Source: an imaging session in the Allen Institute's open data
# Visual cortex from drowsiness to running: slow waves, steady tuning and a wandering eye

For 44 minutes in the middle of this recording, the mouse moved its wheel for only 11 seconds. Its pupil narrowed slowly and sprang open, again and again, and waves of activity swelled and collapsed in its visual cortex in step. Then, seconds into the last film of the day, it began to run, and it ran for 83% of the remaining nine minutes.

The same 1,755 excitatory neurons were therefore seen at both ends of the range of arousal, and twice they changed less than first appears. The large waves of drowsiness altered when the cells burst more than how often, and the cells went on reporting the screen. During running the cells seemed to adopt a new code for a film they had already seen, but much of that change followed the eye, which now pointed about 7.5° away.

## The circuit and the experiment

Primary visual cortex receives signals from the eye through the thalamus. These arrive mainly in layer 4 and pass up to layers 2 and 3, where excitatory cells combine them with input from their neighbours and from other areas. Each cell answers to a small part of the visual field, its receptive field. Inhibitory cells, together with modulators such as noradrenaline and acetylcholine, set how strongly it answers.

The cells described here lay 242 to 322 µm deep, probably in lower layer 3 and the top of layer 4, in a four-month-old female mouse. They carried the calcium indicator GCaMP6s, which brightens after spikes, and were imaged six times a second in six planes spanning a square about 400 µm wide. Many showed up in more than one plane, so 2,433 outlines reduce to an estimated 1,755 cells. The mesh of axons and dendrites between them, the neuropil, also glows, and gives a rough measure of summed activity in the tissue. Signals are given as percentage changes in fluorescence.

The head-fixed mouse had no task. It saw drifting gratings, either filling the screen or confined to a patch over the cells' receptive fields, as well as bright and dark spots, photographs, a two-minute film and a grey screen. Responses began within about 0.2 seconds of a grating's onset, and 65% of cells responded selectively to at least one kind of stimulus. Pupil diameter is given relative to its size during running, and "narrow" means below 46% of that.

## Waves build for many seconds and collapse in one

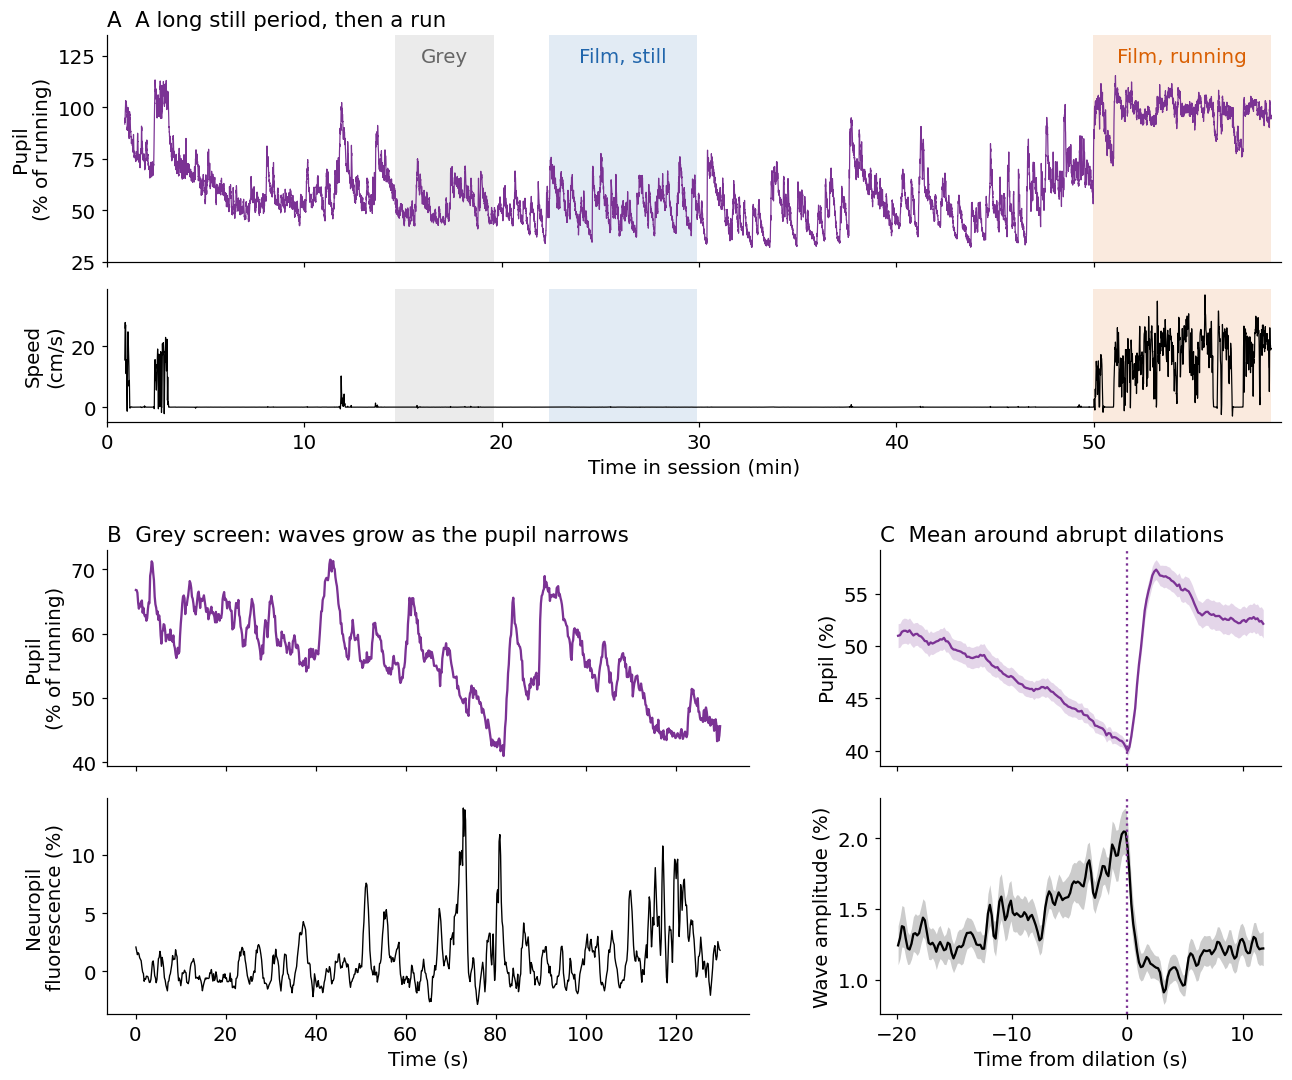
The pupil was narrow for 21% of the long still period. It escaped from that state in 59 abrupt dilations, a median of 26 seconds apart, typically widening by 44% while the wheel stayed still.

As the pupil narrowed, the neuropil broke into irregular waves, measured here between 0.5 and 2 cycles per second and riding on larger, slower swells. The waves were about twice as large with a narrow pupil as with one above 54% (standard deviation 1.4% against 0.7%). Opposite sides of the field rose and fell together, with a correlation of 0.93, and the waves were about equally large at all six depths. They did not need a stimulus. The difference appeared in all seven blocks that contained both pupil states, and on the grey screen it was nearly threefold. Wheel movement cannot explain waves that peaked when the mouse was stillest.

The cycle was lopsided. Wave amplitude crept from 1.2% some twenty seconds before a dilation to 1.7% in the last few seconds, then dropped to about 1.0%. It fell at 48 of the 59 dilations. The fall was half complete 0.3 seconds after dilation began, whereas the pupil took 0.8 seconds to get halfway. Yet the waves gave no clear warning of an arousal. They were about as large at other moments with an equally narrow pupil, when no dilation followed.

Running began from a different state. At all six starts from rest the pupil had already reached 77–94% of its running size. The cells' mean activity rose just before four starts and fell before two, too few to establish any preparatory signal.

Other work shows that noradrenaline fibres in cortex become active about a second before the pupil dilates, and acetylcholine fibres about half a second before (Reimer and colleagues, 2016). A shared burst of these modulators, acting faster on cortex than on the iris, probably ended each bout of waves. Head-fixed mice often fall asleep and can do so with open eyes (Turner and colleagues, 2020). The deepest episodes here may have been light sleep, but without electrical recordings that is a guess.

## Cells burst in step with the waves and keep seeing

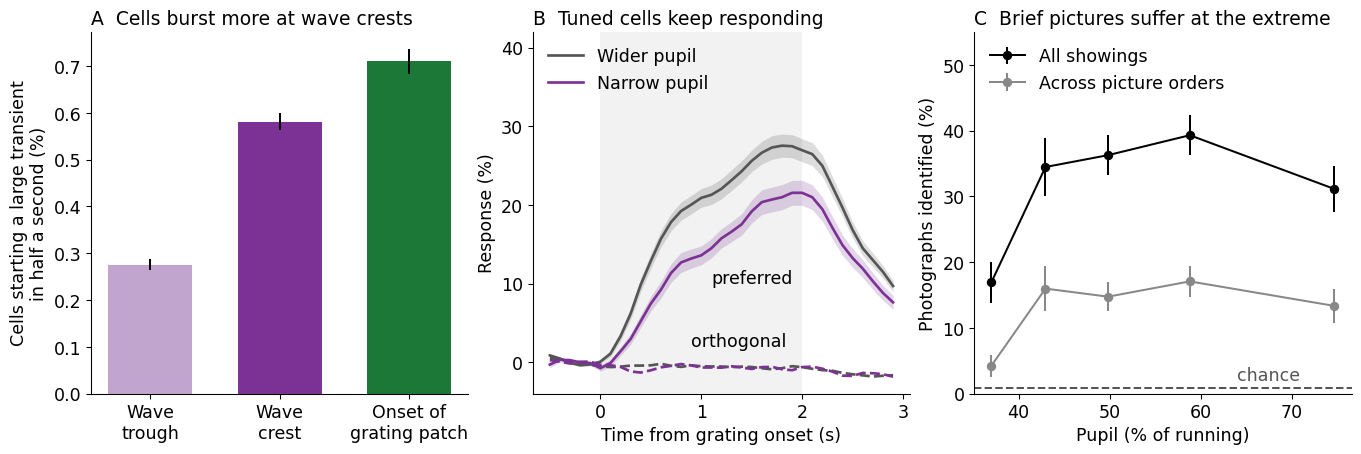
The waves changed the timing of the cells' activity more than its amount. Large calcium transients, which probably mark bursts of spikes, occurred 0.51 times per cell per minute with a narrow pupil and 0.45 times with a wide one. That small excess held in only three of seven blocks. But 0.6% of cells began a large transient in the half-second rising to a crest, against 0.3% in the fall to a trough. On the grey screen both shares were about half as large, and the twofold difference remained. Such small numbers are normal for this sparsely active tissue: even the onset of the grating patch recruited only 0.7% of cells in half a second. Single spikes could have gone unseen.

The size of the waves within cell bodies is uncertain, because neuropil light spills into them. Their shared fluctuation grew by about 60% with a narrow pupil when most of that stray light was discounted, and by 11% when all of it was. Depending on the discount, it came to 8–28% of the wave in the neuropil. The cells' mean response to the patch was a similar share of the neuropil's, 11–30%, so the waves reached the cell bodies nearly as well as a visual stimulus did.

Cells tuned to the grating patch kept their selectivity. With a narrow pupil they gave 77% of the response to their preferred grating that they gave otherwise (95% interval 64–91%), and they still ignored the orthogonal one. Their joint activity identified which of twelve directions was moving on 23 of 27 narrow-pupil trials and on 58 of 64 other trials.

There was a limit. Photographs shown for only 0.3 seconds could be identified, among 118, on 34% of presentations over most of the pupil's range. That fell to 18% when the pupil was below 40%. The pictures came in two fixed orders, so their neighbours in the sequence helped; from one order to the other, the scores were 15% and 4%. The drop rests on just five episodes. Eye position did not explain it, but a smaller pupil also admits less light, so the loss need not be cortical.

A plausible reading is that the drowsy network alternates between active and quiet phases, which gather the cells' bursts into shared moments. A well-matched stimulus still decides which cells respond most. A two-second grating outlasts a typical wave, which may be why it survives better than a brief picture.

## During running, film responses are more reliable, and different

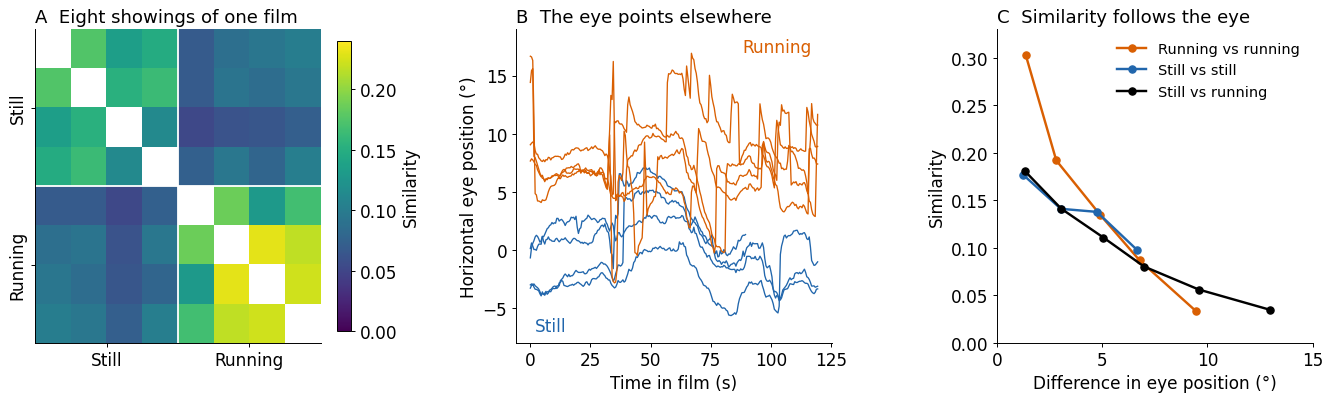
The film played about four times while the mouse was still, and about four more times twenty minutes later while it mostly ran. In the running block, inferred spiking was 30% higher, and large transients rose from 0.6 to 1.1 per cell per minute. The added activity was tied to the film, which argues against mere shaking of the brain. The number of cells that repeated their response well, with a correlation above 0.3 between showings, rose from 238 to 352. None reached that level when showings were shifted in time. The population identified the moment in the film, to within a second, 81% of the time when still and 89% when running. This fits the known boost that locomotion gives to visual cortex, although the running block also came later and with a pupil nearly twice as wide.

But the active cells were partly different ones. Only 126 were reliable in both blocks. Similarity, meaning the correlation between the population's patterns at the same half-second of film on two showings, averaged 0.15 between still showings and 0.19 between running showings. Between a still and a running showing it was 0.08, about half as much. Patterns from one block identified the moment in the other only 57–63% of the time.

Leg movement itself did not seem to be the cause. When the mouse paused during the late film, with its pupil still fairly wide, the old pattern did not return: similarity to the still block remained 0.08.

## Much of the new pattern follows the eye

During the running block the eye sat on average about 7.5° from its earlier position, mostly sideways. It also made 38 large jumps, against three during the still film. Receptive fields mapped with spots moved across the screen as the eye moved, and their displacement provides the scale in degrees. A shift of this size gives each cell a different piece of the film.

The population was very sensitive to such shifts. Between two running showings, away from eye jumps, similarity was about 0.3 when the eye positions agreed within 2°, and 0.05 when they differed by more than 7°. Those showings were minutes apart, in the same state and with nearly the same pupil. Across all comparisons, an offset of about 5.5° halved the similarity (95% interval 4.3–6.9°).

The same rule held between states. For 105 moments, mostly from one 50-second stretch of the film, some still and running showings happened to have the eye aligned within about 2.5°, while others had it more than 7° apart. The aligned pairs had a similarity of 0.18 and the misaligned pairs 0.07. Alignment won at 103 of the 105 moments. The result held under stricter removal of neuropil light.

The eye does not explain everything. Allowing for eye position across the whole film raises similarity between states from 49% to 84% of that within a state (95% interval 76–97%). A stricter comparison, confined to 68 moments when the eye was aligned both within and between states, reaches only 63%, no better than those moments gave without alignment. So roughly a sixth to a third of the similarity is still missing. Arousal, elapsed time and a slight shift of focus could each contribute, and this session cannot separate them.

Sadeh and Clopath (2022) showed that changes in behaviour can pass for drift in the cortical code, and raised eye position as one route. This mouse shows how strong that route can be. Cells with fixed receptive fields will look rewired if arousal moves the eye by a few degrees.

## A full-screen grating adds nothing to the mean activity

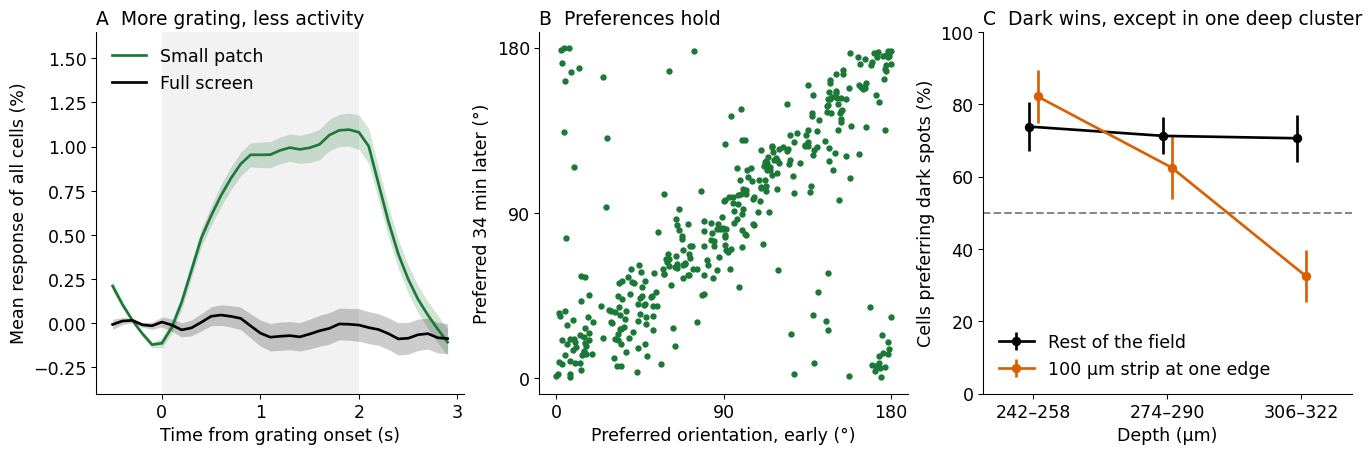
The small patch drove this tissue far better than the whole screen did. It evoked tuned responses in 553 cells (32%), against 280 (16%) for the full screen; shuffled trials gave six and one. Averaged over all cells, the patch raised fluorescence by 0.9%, or 0.3% with all neuropil light discounted. The full screen changed it by −0.1%, indistinguishable from zero. Across all directions together, the full screen excited only 10 cells and suppressed 44. Its strong responses in a few cells at a few directions were offset by small decreases elsewhere.

Cells tuned to the patch kept 55% of their preferred response when the grating filled the screen, and about six in ten lost more than half. Arousal did not produce the difference, since in neighbouring blocks at matched pupil size they kept 50%. About a fifth went the other way and responded more to the full screen, perhaps because the patch missed part of their receptive field. Some of the loss comes from picking cells by their patch response, since cells picked for full-screen tuning kept about 70% with the patch.

This is surround suppression, which in the upper layers of mouse cortex depends partly on somatostatin-expressing inhibitory cells that pool activity over a wide area (Adesnik and colleagues, 2012). Inhibitory cells were not imaged here. What stands out is how complete the cancellation was. A high-contrast pattern covering the screen changed which cells were active without raising the total, at least in a mouse at rest. It may even have held the total down: on eight trials when the full-screen grating was left out, mean fluorescence stood about 1% higher than on neighbouring trials.

## Orientation preferences hold, and neighbours do not share them

The 319 cells tuned to the patch early in the session preferred nearly the same orientation 34 minutes later. The median change was 10°, and 88% stayed within 30°. Interleaved trials differed by 7°, so most of the change was measurement noise. For full-screen gratings the change over 44 minutes was 8°, the same as between interleaved trials. The 190 cells tuned to both sizes agreed between them to a median of 7°. The surround thus altered how much a cell responded and left its preference intact.

Neighbours shared a location in the visual field but little else. Receptive fields progressed across the imaged square by roughly 23° horizontally and 15° vertically. Preferred orientations, however, differed by 45° on average, the value expected by chance, both for cells 15–50 µm apart and for cells more than 200 µm apart. Cells stacked nearly above one another differed by 43°. On the grey screen, close pairs had an activity correlation of only 0.021 and distant pairs 0.016, much of it attributable to neuropil light. This is the intermingled arrangement familiar in rodents. It suggests that each cell's preference rests on its own selection of inputs, which repeated swings of arousal leave in place.

## Most cells prefer dark, except in one deep cluster

Spots revealed a clear receptive field in 261 cells (15%), against at most three by chance. From 242 to 290 µm, 72% of these cells responded best to a dark spot. At 306 and 322 µm only about half did, but the drop was local. In a strip 100 µm wide along one edge of the field, the share preferring dark fell from 72% in the upper planes to 33% in the deepest two. Across the other three quarters of the field it stayed level, at 72% and 71%. The strip and the dividing depth were chosen after seeing the data, but the pattern appeared in both spot blocks, about twenty minutes apart, and in a second measure of activity, inferred spiking.

The deepest cells were also less often tuned to the grating patch, 25% against 35%, and this held across the field. Their signals were no noisier, and they had mappable receptive fields just as often, 16% against 14%, so poorer imaging is an unlikely cause.

Other work shows that mouse visual cortex contains patches dominated by light-preferring or dark-preferring cells, thought to reflect the balance of their thalamic input (Tring and colleagues, 2022). The deep cluster may be one of these. Alternatively, tilted imaging planes may have entered layer 4 first at that edge. In monkeys, the input layer treats light and dark about equally while the layers above favour dark (Yeh and colleagues, 2009). Both readings remain guesses, since no anatomical marker identified the layers in this single small volume from one mouse.

